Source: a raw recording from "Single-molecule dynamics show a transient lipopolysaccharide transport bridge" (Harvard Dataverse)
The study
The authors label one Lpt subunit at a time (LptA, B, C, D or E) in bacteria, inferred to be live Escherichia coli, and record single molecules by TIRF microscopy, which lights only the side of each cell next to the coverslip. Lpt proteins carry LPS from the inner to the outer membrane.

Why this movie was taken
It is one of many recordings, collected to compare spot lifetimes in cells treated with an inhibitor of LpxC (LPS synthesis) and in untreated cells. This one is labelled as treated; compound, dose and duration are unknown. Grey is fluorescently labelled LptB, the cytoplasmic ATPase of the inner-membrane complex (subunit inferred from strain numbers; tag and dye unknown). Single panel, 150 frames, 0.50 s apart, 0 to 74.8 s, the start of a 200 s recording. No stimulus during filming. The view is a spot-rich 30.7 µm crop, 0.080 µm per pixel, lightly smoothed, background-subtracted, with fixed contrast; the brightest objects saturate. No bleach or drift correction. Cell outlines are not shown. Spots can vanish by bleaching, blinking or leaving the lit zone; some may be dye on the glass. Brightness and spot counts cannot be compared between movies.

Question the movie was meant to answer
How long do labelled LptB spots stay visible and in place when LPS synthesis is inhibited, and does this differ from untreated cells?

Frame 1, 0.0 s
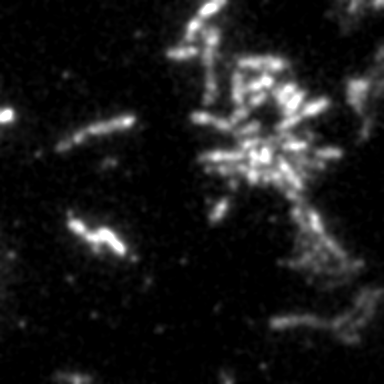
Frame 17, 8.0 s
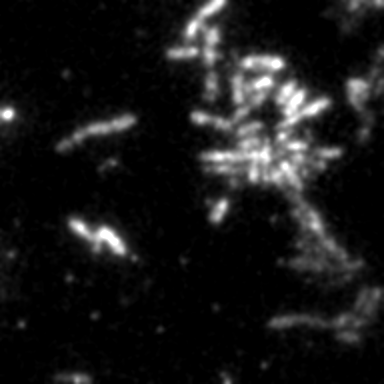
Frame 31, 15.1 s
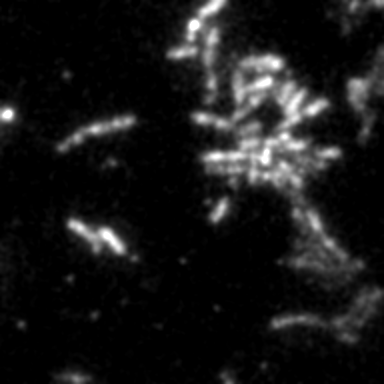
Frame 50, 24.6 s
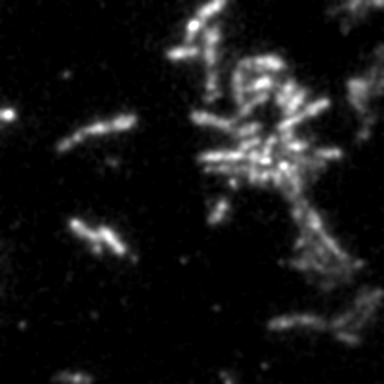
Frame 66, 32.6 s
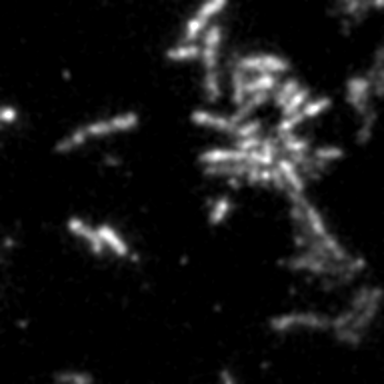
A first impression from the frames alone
One probable single LptB or dimer stays in place at least 39 s, with a brief reappearance. Frames and notes give a small spot fixed from the start to about 39 s, lost within one to two seconds, with a spot at the same place at about 42 to 44 s. It is the only near-single-molecule dwell in the clip and occurs despite presumed LPS starvation, so at least one long-held LptB state may remain (inference). Reappearance fits dye blinking or a second capture at the same address.

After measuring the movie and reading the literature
One LptB spot sits still 39 seconds
In one bacterium from a culture treated to block LPS synthesis, a single dot of labelled LptB, about as bright as one dye molecule, stayed put for 39 seconds and then vanished abruptly; this is one of three such late losses in the clip, it may only be bleaching, and the dot that briefly came back was fainter and soon replaced by a wandering one.

LptB is the ATPase of the inner-membrane part of the LPS transport machine. A stationary LptB may belong to a bridge to the outer membrane, so a long one in a cell starved of LPS would matter. The deciding tests, dye dark times in fixed cells and cell outlines, cannot be run here; what follows concerns one spot in one cell.

It is real. A diffraction-limited spot on the dim half of the isolated cell stays at one place from frame 1 to 78 and is lost within about 2 s; one step fits better than any slow decay tried, with or without a background template. Glass spots pasted at the same place wobble as much or more, so no motion is detected. Against a clean single dye: amplitude wanders from 46 to 79 and peaks at frame 74, a second step after frame 106 improves the fit, and the drop of 52 exceeds all seven glass drops of the clip (23-50), although it equals the in-cell median of 49.5. One dye is likely, two possible.

The return is real but weak. At frames 85-89 a fainter spot appears within error of the old place, a level that none of 57 later windows reaches. It does not stay: from frame 90 a spot of similar brightness lies about 0.4 um away and shifts along the same segment. A passing mobile LptB explains this best; continuity is inferred, and blinking is not excluded.

The dwell is not unique. Three of 8 strict abrupt in-cell losses in this clip come at or after 39 s, with none in the time-reversed control. The other treated movies give 11 against 4, 1 against 0 and 6 against 0; the untreated ones give 5 against 10 and 2 against 7. So such dwells repeat in treated movies, while the untreated movies can neither show nor exclude them. I claim no drug effect: two controls, brightness changes, drift and incomparable counts forbid it.

Limits: the spot is present at frame 1 and its loss may be bleaching, so 39 s is minimum visibility and not a binding lifetime. About 0.05 lasting glass spots are expected under this cell but about 3 under all cells in view, and the spot was picked after looking.

The source could not be opened; its record assigns this movie to Figure 3c, so events like this are its raw material. The nearest paper opened, PMC8727689, infers Lpt disassembly under an LpxC inhibitor from bulk blots; one held LptB neither contradicts nor extends it. Verdict: a well-measured, ordinary single-molecule dwell.

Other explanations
Exclusive with the explanation above; together about 45%.
1. Dye on the glass or stuck to the envelope under this cell, 20%. FOR: amplitude and jitter match glass spots; 6 glass spots above amplitude 35 last 39 s or more here, 0.0097 per um2, so about 0.05 expected under one 5-6 um2 cell and about 3 under all 323 um2 of cells. AGAINST: no glass spot above amplitude 20 shows a clear loss at or after 39 s. Dimmer ones do: (124,302) halves near frame 90 and (128,173) vanishes near frame 120.
2. Same fixed molecule blinking off for about 3 s, 15%. FOR: position within error; 0 of 57 later windows match by chance; 14 of 227 in-cell losses return within 10 s. AGAINST: weaker on return and then replaced by a spot 0.4 um away; 1 of 21 glass losses returns.
3. Release and second capture at the same address, 5%. One 2.5 s visit cannot show it.
4. Small cluster of several dyes, 4%. FOR: amplitude peak at frame 74 and drop above glass. AGAINST: one sustained abrupt loss; slow decay models fit worse.
5. Artefact, 1%. Drift is sub-pixel, glass spots are steady, and the result survives removing the template.

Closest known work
Nearest paper opened: PMC8727689 (passages). Same perturbation class: LpxC inhibitor LPC-058 leads to LptA and LptD degradation, read as disassembly of the Lpt machine without LPS. It uses bulk western blots, no single molecules. What is left as new is only one apparent LptB dwell in one treated cell; it neither contradicts nor extends that result.
PMC10842706 (source; not openable): same data; LptB lifetimes with inhibitor are its subject.
PMC11898776 (passages): states that single-molecule experiments detected Lpt bridges in E. coli, citing the source; no LptB dwell.
PMC11458178 (passages): LptB2FGC in vitro; cites the source in general.
PMC10794137 (passages): an antibiotic that traps LPS in the transporter; no live-cell dwell.
PMC13742822, PMC12738788, PMC13181209 (word search inside): nothing on LptB dwell in cells.

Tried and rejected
Drift or focus: rejected. Slow decay of a cluster: line, exponential and long ramps fit worse. Jitter as proof that the spot is in the cell: pasted glass spots reproduce it. Single-frame positions with a 4 px limit were clamped after frame 89 and replaced by wider fits. My earlier statement that similar dwells occur in the untreated movies is withdrawn: those counts do not exceed their time-reversed controls. Processing: smoothing, 2x enlargement and fixed background subtraction cannot create an abrupt loss at one place, and the no-template trace agrees. But TIRF images are a projection that cannot separate glass, envelope and cell, smoothing hides close neighbours, the crop was chosen spot-rich, the spot was chosen after looking, and the 75 s excerpt of 200 s cuts dwells at both ends.

